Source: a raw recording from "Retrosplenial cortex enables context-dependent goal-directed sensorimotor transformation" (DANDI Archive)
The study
Thirsty head-fixed mice lick for water within 1 s of a 3 ms single-whisker deflection, rewarded only during one of two background noises alternating every 20 trials; licking after a 10 ms tone is always rewarded. The authors ask how context changes the flow of cortical activity from sensation to movement.

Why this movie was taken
It is one of many sessions imaging left dorsal cortex through the cleared skull of awake mice; nobody chose it for what it shows. Widefield jRGECO1a (line inferred): brighter means more population calcium, but blood volume and movement also alter brightness. One dF/F panel: anterior right, lateral up, midline along the bottom; top right corner is outside the brain. Pixels 27.8 µm. Brown noise, whisker not rewarded: whisker deflection 2.9 s (first lick ~3.3 s, no water), no-stimulus trial 12.8 s (no lick), whisker deflection 24.3 s (no lick). Other movements are not listed. 200 frames, 0.15 s apart, 15 raw frames averaged each, 0-29.85 s; each pixel's 25th percentile subtracted; black -2.5%, white +6.6%. No haemodynamic, motion or bleaching correction applied here. Approximate atlas positions (x from left, y from top, %): whisker S1 (36,42), whisker S2 (34,26), tongue/jaw M1 (74,52), whisker M1/M2 (70,81), retrosplenial (43,90).

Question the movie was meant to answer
Does brightness change around whisker deflections, licking or the no-stimulus trial, where and when, and does it also change at other times?

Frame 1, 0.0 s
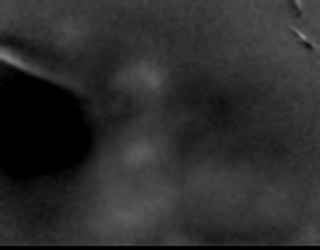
Cortical neurons across the left hemisphere carry jRGECO1a, so brightness reports calcium summed over thousands of cells and their processes, mixed with blood-volume and movement effects. A whisker deflection normally drives brainstem and thalamus, then whisker S1 and S2, which project to whisker motor cortex. If the mouse decides to lick, tongue/jaw motor cortex is recruited and activity often becomes widespread. Here brown noise means the whisker earns no water, so the experiment asks whether a similar sensory input is kept from reaching action. One whisker trial with licking, one without and a no-stimulus trial allow that comparison.

Now, nearly three seconds before the first deflection, the cortex is awake but only weakly and unevenly active. Modest patches stand out just anterior to whisker S2, medial to whisker S1 and near retrosplenial cortex, while the region around tongue/jaw M1 is comparatively dim, giving no sign of strong licking-related activity. The patches probably reflect spontaneous activity or small body or whisker movements, which are not listed. The posterior cortex, probably including visual areas, lies far below its own baseline. A synchronized pause in the firing of its neurons could do this, and an optical or movement effect could too; one frame cannot decide. The bright streak along its lateral border is a large surface vessel, not a rim of active tissue.

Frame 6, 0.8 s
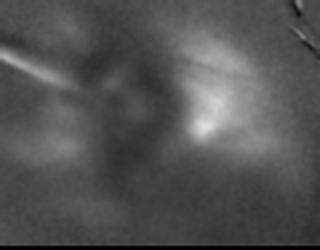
Anterior sensorimotor cortex becomes strongly active about two seconds before any whisker deflection, so this event arises from the mouse's own state or behaviour. A faint focus between whisker S1 and tongue/jaw M1 appears by 0.3 s, sharpens by 0.5 s, then recruits neighbouring cortex laterally and anteriorly, reaching the edge of tongue/jaw M1 by 0.8 s. This territory probably includes forelimb and orofacial somatosensory cortex, so a paw or mouth movement, with its sensory feedback, is a likely but unverified cause. Local excitatory connections could carry the spread. Whisker S1 stays comparatively dim after a weak, brief patch nearby, arguing against a general rise in arousal or illumination.

Posterior cortex climbs out of its trough over about 0.6 s, then brightens modestly, probably in visual areas. That return is too fast for slow blood flow alone. It fits neurons resuming firing together after a pause, although an optical disturbance could also contribute; the nearby vessel changes little meanwhile.

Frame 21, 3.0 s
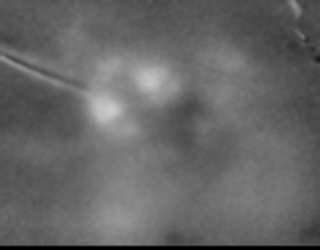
Whisker sensory cortex is now probably responding to the deflection at 2.9 s. By 3.0 s neurons in or beside whisker S1 form a compact focus, rising from below baseline to nearly 4% in one frame, and whisker S2 brightens clearly. Thalamic input followed by S1–S2 exchange would act this fast. A second strong focus lies anterior to S2, perhaps in neighbouring face territory, but that spot was already active at 2.7 s and visible as the deflection arrived, so it is at least partly ongoing activity. Whisker M1/M2 and cortex near retrosplenial brighten diffusely, as expected if activity spreads from S1, but vessel and brain edges shift in this same frame, so movement may contribute. Whisker S1 territory also had weaker patches at 2.1 and 2.7 s, so not all of its activity need be evoked.

Before the deflection, anterior sensorimotor cortex fires in repeated bouts: it fades at 1.2 s, surges to its strongest at 1.4 s, is off by 1.7 s, and returns at 2.1 and 2.7 s. Repeated self-generated movements probably drive it. Most of it collapses at 2.9 s, and tongue/jaw M1 shows no focal rise by 3.0 s, though the first lick is only about 0.3 s away.

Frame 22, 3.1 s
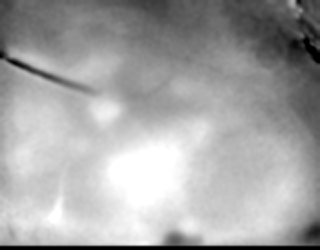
Activity now spreads from whisker cortex to most of the dorsal hemisphere, just before or as the first lick begins, since this frame ends near 3.3 s. The strongest rise is not in tongue/jaw M1 but medial to whisker S1, toward retrosplenial cortex, where a broad patch goes from near background to beyond the display range in one frame. This is probably hindlimb and trunk sensorimotor cortex, so the mouse may be bracing or shifting its body as it starts to lick.

The whisker S1 focus persists in place, while the one anterior to S2 no longer stands out. Whisker M1/M2 and medial posterior cortex brighten broadly; tongue/jaw M1 rises only with its surroundings, and far lateral cortex less. A jump within 0.15 s is too fast for blood flow alone and suggests neuronal recruitment, but the darkened vessel and shifting brain edge show that movement contributes. Sensory spread, lick command and body feedback cannot be separated here.

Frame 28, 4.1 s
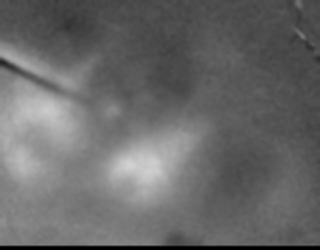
The cortex is winding down from its widespread activation, but unevenly, so limb and trunk cortex outlasts the whisker response. The whisker S1 focus drops sharply by 3.3 s and is barely distinct by 3.5 s, as expected after a single brief deflection; only a faint spot there returns from 3.8 s. Around the first lick, a band lateral to tongue/jaw M1 stays modestly active until 3.6 s, then fades. It probably carries orofacial sensation and licking-related activity, but tongue/jaw M1 shows no focus of its own. Whisker M1/M2 also dims.

The patch medial to S1 shrinks, then expands anteriorly again at 3.6 s before declining. Indicator decay alone cannot explain that rebound, so a renewed body or forelimb movement is likely. A vessel reverses contrast in the same frame, supporting movement but also warning of a motion contribution. Posterior, probably visual, cortex remains moderately active at 4.1 s, perhaps reflecting lingering arousal.

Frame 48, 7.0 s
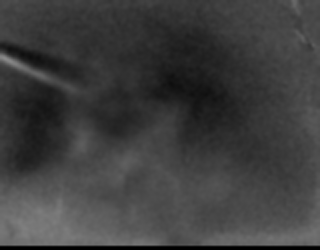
Limb and trunk cortex fires one more strong bout, then much of the hemisphere settles into a quieter state. The patch medial to whisker S1 weakens by 4.5 s. A compact focus in whisker S1 then fires abruptly at 4.7 s, almost as strongly as after the deflection, and limb and trunk cortex builds to its own peak by 5.0–5.1 s, with a weaker patch anterior to S2. No deflection occurs then, so whisking or body movement with sensory feedback probably re-engages these areas, perhaps whiskers first and body next. The focal activity is gone by 5.6 s, and by 7.0 s lateral and sensorimotor cortex are dim, while medial posterior cortex, toward retrosplenial, stays moderately bright.

Posterior, probably visual, cortex switches between bright and dark within about half a second, dark at 4.5 s, patchily around 6 s and again at 7.0 s. This recurrence makes synchronized neuronal quieting a plausible cause. Branching vessels brighten from 5.6 to 6.6 s, suggesting blood changes or tissue displacement; delayed blood-volume increase could therefore deepen the slower sensorimotor dimming.

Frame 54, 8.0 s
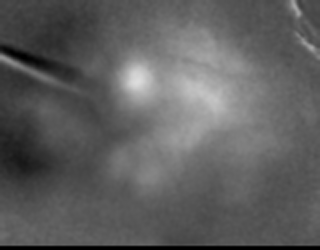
The quiet cortex re-engages in two waves with no deflection, so this is probably another self-generated movement. By 7.2 s, limb and trunk cortex medial to whisker S1 activates alongside a tiny whisker S1 focus and a brighter retrosplenial territory. The nearby vessel reverses contrast then, consistent with body movement that also affects the signal. Medial activity extends anteriorly but wanes by 7.7 s, when the whisker S1 spot has nearly gone.

Cortex anterior to S2, faintly active at 7.5 s, then strengthens steadily into the brightest focus at 8.0 s. From 7.8 s a broad arc of probable orofacial and forelimb cortex joins, touching the edge of tongue/jaw M1, while whisker M1/M2 rises little. This order suggests a body adjustment followed by face or paw movement, although common input could also produce it.

Lateral sensorimotor dimming lifts between 7.2 and 7.5 s, making the delayed blood-volume contribution I proposed less likely. Posterior, probably visual, cortex partly recovers, then darkens again as anterior areas activate.

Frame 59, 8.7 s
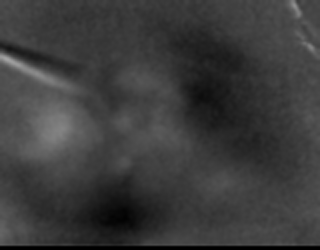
The anterior wave ends and activity breaks into local, changing patches, so self-generated cortical dynamics continue without a deflection. The arc of probable orofacial and forelimb cortex holds until 8.1 s, collapses by 8.2 s and sinks below its baseline by 8.7 s. The dark zone follows the formerly active territory, which suggests quieting or inhibition after the burst. A delayed blood-volume rise could contribute there.

The focus anterior to S2 fades, then revives and broadens anteriorly by 8.6 s while a weaker patch appears just lateral to whisker M1/M2. Such paired activity would fit face or whisker sensory cortex coupled with motor cortex, perhaps during whisking. Both drop sharply by 8.7 s.

Posterior, probably visual, cortex does the opposite: its dark region clears by 8.4 s and a patch strengthens through 8.7 s. Near retrosplenial cortex, brightness plunges between 8.4 and 8.7 s without strong local activity beforehand. That is fast for blood flow, and the vessel and brain edge look fairly steady, so synchronized neuronal quieting is likelier.

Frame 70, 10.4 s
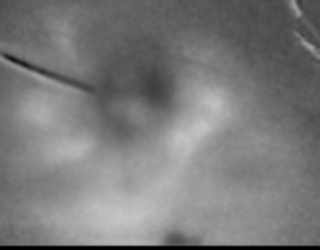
Without any deflection, whisker-related cortex fires strongly, so the awake mouse can generate such activity itself, probably through whisking or face movement. It starts from a divided hemisphere: at 8.9 s limb, trunk and retrosplenial cortex plunge about 2% below baseline while a band of probable orofacial cortex lights up. By 9.0 s neurons between whisker S1 and S2 form an intense focus that extends anteriorly and medially, and most of the medial trough lifts. At 9.3 s the focus becomes a band toward probable forelimb cortex, and a patch appears at whisker M1/M2, consistent with sensory-to-motor spread or shared drive. By 9.6–9.8 s the S1–S2 activity shrinks while probable orofacial cortex and the region around tongue/jaw M1 brighten modestly. The vessel and brain edge stay fairly steady, favouring neuronal activity over movement artefact.

The formerly active S1–S2 territory darkens from 9.8 s and is deep by 10.1 s as posterior, probably visual, cortex brightens. This again fits post-burst quieting, with a possible delayed blood-volume contribution. By 10.4 s much of the hemisphere brightens, strongest in retrosplenial territory and a band of probable forelimb cortex, while S1–S2 remains comparatively dim. The vessel reverses contrast then, so a body movement probably both drives and distorts this broader rise.

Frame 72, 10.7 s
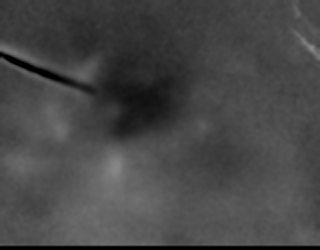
The broad activation ends almost as abruptly as it began, and most cortex is back near its baseline by 10.7 s, as expected if a brief body movement had driven it. Probable forelimb cortex switches off first at its anterolateral end, leaving a shorter medial band at 10.5 s and only a tiny spot at 10.7 s. Posterior, probably visual, cortex briefly sharpens into a focus at 10.5 s before fading. A small patch of probable limb or trunk cortex medial to whisker S1 and a weak retrosplenial glow outlast the rest.

The S1–S2 territory shares in that transient: whisker S1 lifts above baseline at 10.4–10.5 s, although a dark pocket persists just anterior to it, then the whole territory drops back into its trough within one frame. So steep a fall cannot be blood volume alone. It looks like loss of shared excitatory drive as the broad event ends. The persistently dark vessel fits blood-volume change or displaced tissue, and the collapse is fast for indicator decay alone, since jRGECO1a in visual cortex neurons halves in about 0.4 s (PMC4846379), so movement probably exaggerates it.

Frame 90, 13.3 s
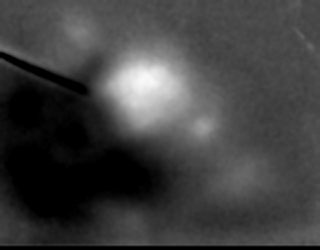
Without any whisker deflection, the cortex just anterior to whisker S1 and S2 fires its strong burst again, so such activity cannot by itself be read as a stimulus response. The no-stimulus trial begins at 12.8 s; a weak patch there at 12.9 s strengthens by 13.1 s and becomes an intense focus by 13.3 s, reaching the edges of S1 and S2. A smaller focus toward tongue/jaw M1 and a faint patch lateral to whisker M1/M2 accompany it. Whisking or face movement is the likely cause, and no lick response was recorded in this trial.

Beforehand, limb and trunk cortex fires a distinct bout at 10.8–11.0 s, probably a body adjustment, then falls below baseline. The S1–S2 territory recovers by 11.6 s, and activity alternates across the hemisphere. Frontal sensorimotor cortex is dark at 11.9–12.0 s while posterior cortex is active, then brightens broadly by 12.5 s together with the whisker-adjacent cortex. That reversal is too fast for blood volume alone.

As the burst grows, medial posterior and limb/trunk cortex go dark at 12.9 s, partly recover, then fall much deeper at 13.3 s, when the trough also takes in probable visual cortex. The vessel stays fairly steady, favouring coordinated neuronal quieting, though vascular effects remain possible.

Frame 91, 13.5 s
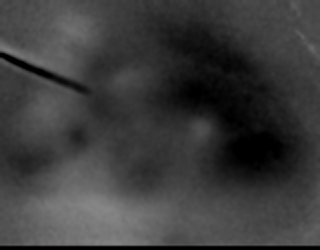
The whisker-adjacent burst shuts off within one frame and the cortex flips to the opposite pattern: frontal sensorimotor areas quiet while posterior and medial areas recover. The focus anterior to whisker S1 and S2 leaves only a faint remnant, while the smaller one toward tongue/jaw M1 dims but persists. A dark arc now runs from anterior to S2, along the edge of tongue/jaw M1, to cortex lateral to whisker M1/M2. Its deepest parts lie outside the burst's core, so simple post-burst quieting explains them poorly; a coordinated withdrawal of drive or recruited inhibition is more likely. This need not mean that licking is suppressed, because frontal cortex also darkened at 12.0 s, before this trial.

Probable visual and limb/trunk cortex return near baseline and retrosplenial territory brightens, too quickly for blood volume to explain the earlier darkness. The burst's loss also seems faster than jRGECO1a decay alone allows; although the vessel barely moves, an optical contribution remains possible.

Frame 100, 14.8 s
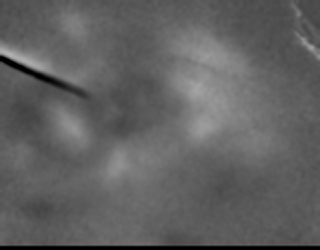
Posterior cortex switches off and on as a unit before limb and then face cortex re-engages. At 13.7 s visual, retrosplenial, limb/trunk and whisker S1 cortex all plunge together far below baseline, the widest trough so far; most of the posterior part recovers at 13.8 s, plunges again at 14.0 s and is back by 14.1 s. Counting the drop at 13.3 s, posterior cortex falls silent three times, about 0.3 s apart. That is no travelling wave but a rhythm near 3 Hz, or a faster one undersampled here. Bouts of about 5 Hz oscillation are known in visual and retrosplenial cortex of awake mice (PMC12894671), though this trough also takes in somatosensory cortex. Synchronized loss of excitatory drive fits better than blood volume, although the swings are steep for jRGECO1a decay. Whisker S1 differs: it stays dark from 13.7 to 14.0 s and recovers more slowly, while frontal cortex returns toward baseline.

By 14.4 s limb and trunk cortex is broadly active, while a dark patch remains just anterior to S1–S2. By 14.6–14.7 s its activity narrows to a band with foci in probable hindlimb/trunk and forelimb areas, and at 14.8 s extends laterally into orofacial cortex and toward tongue/jaw M1. A body then face movement is likely; the vessel border brightens from 14.4 s, so displacement may contribute. This comes about 2 s into the no-stimulus trial, after its 1 s response window, so an unlisted lick is possible.

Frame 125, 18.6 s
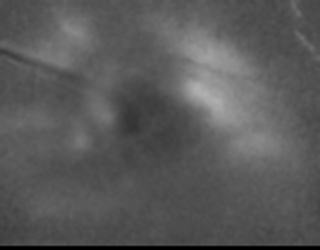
Self-generated activity recruits two sensorimotor territories, sometimes one at a time and sometimes together, with no deflection. Probable orofacial and visual cortex are active at 15.0–15.3 s, the whisker-adjacent cortex just anterior to S1 and S2 joins at 15.5 s, and most of the hemisphere is quiet by 15.9–16.1 s. The frontal orofacial band reaching tongue/jaw M1 then activates alone at 16.4–16.5 s, lapses at 16.7 s as the whisker-adjacent cortex goes dark, and returns. At 17.0–17.1 s both territories fire strongly at once. The band drops out by 17.3 s, but whisker-adjacent cortex continues, reaches the strongest focus so far at 17.7 s, and broadens medially and anteriorly by 18.0 s before shutting off within one frame. By 18.6 s the orofacial band is moderately active again while cortex beside S1 is dark.

Because the two are strongly co-active at 17.0–17.1 s, competition through inhibition cannot be the rule here. Overlapping whisking and mouth or paw movements, drawing on partly shared drive, fit better. Limb cortex, dark beside the 17.4 s focus, partly recovers as the burst expands, so that quieting is brief. Whisker M1/M2 never forms a comparable focus.

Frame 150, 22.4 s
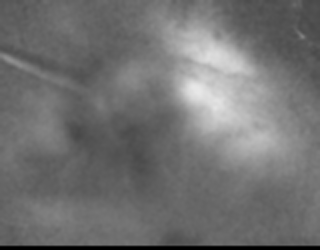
Frontal orofacial cortex swings from quiet into its most sustained activation so far, with no deflection, so the mouse is probably chewing, grooming or licking on its own. The band fades by 19.2 s and sinks well below baseline by 19.8 s, while neurons just anterior to whisker S1 and S2 form a focus. By 20.4 s that focus has become a dark trough. Limb and trunk cortex leads the next event, active at 20.7–20.9 s, and the orofacial band follows, strong by 21.1 s, peaking at 21.3–21.6 s and still active at 22.4 s after a brief partial lapse near 22.1 s. Body movement leading into a face or paw movement would give this order. Tongue/jaw M1 reaches about the same level as around the 3.3 s lick, but here it stands well above the rest of the hemisphere, whereas then it rose only with its surroundings. Whisker M1/M2 rises little.

The reversal at 19.8 s could suggest competing circuits or alternating movements, but from 21.3 to 21.9 s whisker-adjacent cortex is clearly active alongside the band, so the two are not exclusive. The vessel turns bright from 21.1 s and the whole hemisphere lifts, so a lasting body shift or blood-volume change may add to the neuronal rise.

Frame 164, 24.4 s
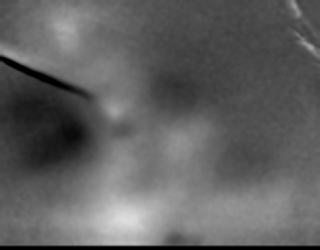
Whisker S1 has probably just answered the second deflection, at 24.3 s, but without recruiting frontal lick areas. In the first moments after it, a broad focus spans the border between S1 and S2; by 24.4 s that has shrunk to a small S1 spot, S2 is modestly bright, and retrosplenial territory and a band toward whisker M1/M2 rise out of a dark trough seen at 24.1 s. Orofacial cortex and tongue/jaw M1 stay dim, fitting the absence of a lick response. How much of the S1–S2 focus is evoked is uncertain, because cortex just anterior to it was already strongly active at 24.0–24.1 s and a similar S1 spot appeared at 23.1 s without a deflection. One trial cannot show that context blocked the signal, and the vessel and brain edge shift sharply now, so movement may inflate the medial rise.

The deflection also met a changing cortex. The orofacial band surged again at 22.6 s and collapsed by 23.1 s, making the lasting blood-volume change I suggested less likely. Limb/trunk patches followed, then foci anterior to S1–S2 and in probable forelimb cortex at 24.0–24.1 s; the former is now dark. Probable visual cortex is also deeply dark, a trough already beginning before the stimulus.

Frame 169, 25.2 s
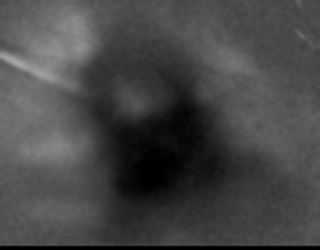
The unrewarded whisker response dies out without leading to a lick, then limb and trunk cortex quiets abruptly. The S1 focus weakens by 24.6 s and is barely distinct by 24.8 s. Retrosplenial activity shrinks while a patch anterior to whisker M1/M2 brightens briefly, which fits forward spread or a small body adjustment. The vessel also flips from dark to bright by 24.8 s, so movement probably inflated the medial rise. Tongue/jaw M1 forms no focus.

At 25.1 s the whisker-adjacent cortex just anterior to S1, dark since 24.4 s, rebounds, while a shallow trough appears in limb/trunk cortex. By 25.2 s that trough is deep and reaches toward whisker M1/M2 and forelimb cortex, leaving a shrunken whisker-adjacent patch. Probable visual cortex has recovered. The vessel and brain edge are now fairly steady, favouring coordinated loss of excitatory drive, although the plunge seems fast for jRGECO1a decay alone. Similar troughs occurred without deflections, so this is not evidence of context suppressing licking.

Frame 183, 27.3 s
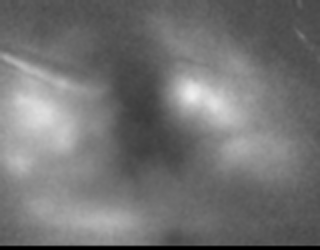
Probable visual cortex now builds a sustained activation of its own, with no deflection, and retrosplenial cortex joins it, suggesting an internally driven change in arousal or a self-generated movement. Visual cortex was brighter after the first deflection, but then it rose with the whole hemisphere. A compact posterior patch appears by 26.1–26.3 s, intensifies through 27.0 s as the retrosplenial band brightens, and persists at 27.3 s. No visual stimulus is listed, but in other mouse work movement and arousal alone raise visual activity. The patch's sharp local shape favours neurons, although its slow growth beside a bright vessel leaves room for a blood-volume contribution.

First, the trough in limb/trunk cortex gives way by 25.5 s to one anterior to whisker S1–S2 and another between tongue/jaw M1 and whisker M1/M2. The vessel turns dark then, so movement may exaggerate this shift. The whisker-adjacent cortex rebounds into a focus by 25.9 s, then quiets again.

Whisker S1 lights briefly at 27.0–27.2 s, at the front of the posterior activation, although no whisker was deflected. By 27.3 s that spot has dimmed and probable forelimb and orofacial cortex fires strongly, extending into tongue/jaw M1. A paw or mouth movement is likely.

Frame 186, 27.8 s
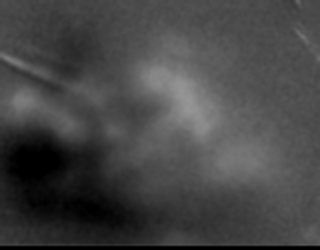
Posterior cortex drops out of its sustained activation in two steps, as if shared excitatory drive were withdrawn. Retrosplenial cortex loses most of its activity by 27.4 s, while the visual patch fades more gradually through 27.6 s. Then, within one frame, probable medial visual cortex and the adjoining posterior retrosplenial territory plunge far below baseline, sparing a weak lateral remnant of the patch. The trough is centred medial to the patch's peak, so local post-burst quieting explains it incompletely. It is too abrupt for a blood-volume change, and probably for jRGECO1a decay alone. The vessel gains a dark edge in that frame, so movement may deepen it.

The strong forelimb–orofacial activity also shrinks by 27.4 s, then becomes a weaker arc reaching back toward S2 as the dark pocket between S1 and S2 largely fills by 27.8 s. Modest activity persists at the medial edge of tongue/jaw M1. Sensorimotor cortex is thus partly engaged while posterior cortex is quiet, with no deflection.

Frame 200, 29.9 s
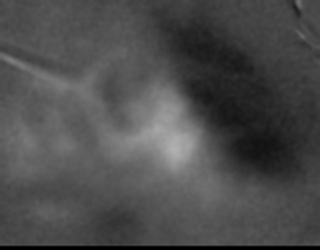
Visual cortex stays silent for about half a second while whisker-adjacent cortex fires, and then the two sensorimotor territories swap with no deflection, so the recording ends in self-generated activity. The posterior trough lasts until 28.2 s. Whisker-adjacent cortex just anterior to S1–S2 fires from 28.1 s, is strongest at 28.4 s, then falls into a dark pocket by 28.8 s while the orofacial band activates strongly, reaching tongue/jaw M1. Probable visual cortex recovers over the same second to strong activity by 28.7–29.1 s, so posterior and frontal cortex are active together, then it subsides. The band fades from 29.1 s and collapses at 29.3 s. By 29.6 s an intense focus sits at the anterior edge of S1–S2, and by 29.9 s activity has moved medially and anteriorly into probable forelimb cortex, while orofacial cortex and tongue/jaw M1 lie well below baseline. Whisking alternating with mouth then paw movements would fit; local inhibition could sharpen the swap, and delayed blood volume could deepen the frontal darkness. The vessel is fairly steady after 28.1 s, favouring neurons.

Overall, undriven activity here matches that around the second deflection and locally rivals the first, but no undriven event engages the hemisphere as strongly as the 3.1 s activation. Isolating whisker or context effects still needs many averaged trials and movement records.

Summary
Cortical neurons in an awake mouse combine sensory input with movement commands, movement feedback and changing internal state; jRGECO1a reports the summed calcium, mixed with blood-volume and movement effects. After the first deflection (2.9 s), whisker S1 formed a focus at 3.0 s, S2 brightened, and most of the hemisphere followed by 3.1 s, strongest in probable limb/trunk cortex, as the mouse began to lick. The S1 focus faded by 3.5 s. After the second (24.3 s), a brief S1–S2 focus shrank to an S1 spot by 24.4 s and retrosplenial and medial cortex rose, but tongue/jaw M1 formed no focus and no lick response followed.

Between trials the cortex stayed vigorously active, though never as widely as at 3.1 s. Whisker-adjacent cortex fired intensely at 9.0, 13.3 and 17.7 s. Frontal orofacial cortex was strongest and most sustained around 21.1–22.6 s and sank far below baseline by 29.9 s. Limb/trunk cortex fired repeated bouts (5.1, 10.8, 20.9 s). Posterior cortex repeatedly fell dark and recovered, often within half a second. Whisking, mouth, paw and body movements probably drove much of this.

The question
Partly. Brightness changes around both deflections: whisker S1 at 3.0 and 24.3–24.4 s, then broad activity at 3.1 s with the licked trial but a smaller, mainly medial rise with the unlicked one. The 3.1 s event is the largest of the recording, averaging 3.5% over the hemisphere against at most 2% in any event outside it, yet tongue/jaw M1 rose then only with its surroundings. Another recording of this mouse shows the same sequence, whisker S1–S2 then the hemisphere with limb/trunk cortex strongest, after a licked deflection; but limb/trunk cortex was also strong there around an unlicked one, so it is not a lick signal. In the no-stimulus trial (12.8 s), cortex anterior to S1–S2 was intensely active at 13.3 s and quiet by 13.5 s. Local changes rival or exceed the evoked ones at other times: whisker S1 at 4.7 s nearly matched its response to the first deflection and exceeded that to the second. Vessel and edge shifts at 3.0–3.1 and 24.4 s confound the evoked signals. With one trial per outcome and only brown noise, context effects cannot be judged.

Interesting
1. Whisker-adjacent and frontal orofacial cortex sometimes trade places (18.0–18.6, 28.4–28.8, 28.8–29.6 s) but more often fire together (12.5, 17.0–17.1, 21.3–21.9, 24.0 s), about twice as often as chance would give. Simple competition is therefore unlikely; overlapping whisking and mouth or paw movements with partly shared drive fit better. I am fairly sure of the pattern, though light scatter between neighbours adds to it, and unsure of the cause. Face and paw video, then optogenetic silencing of one area, would test it.

2. Posterior cortex switched off and on as a unit at 13.3, 13.7 and 14.0 s, about 3 Hz or a faster rhythm undersampled. Bouts near 5 Hz are known in visual and retrosplenial cortex of awake mice (PMC12894671), so synchronized loss of excitatory drive is plausible. A calcium-insensitive tdTomato mouse showed no such one-frame swings in visual or sensorimotor cortex, only at vessels, midline and edges. My confidence that neurons take part is moderate, because that is another animal and the swings are steep for an indicator that halves in about 0.4 s (PMC4846379). Faster frames, electrodes and reflectance imaging would help.

3. Probable visual and retrosplenial cortex built sustained activity from 26.3 to 27.3 s without a listed visual stimulus, then fell silent until 28.2 s. Arousal or movement could drive the rise; I am moderately sure it is neuronal, with low confidence in the cause. Repeating in darkness with pupil and body tracking and haemodynamic correction would separate these.

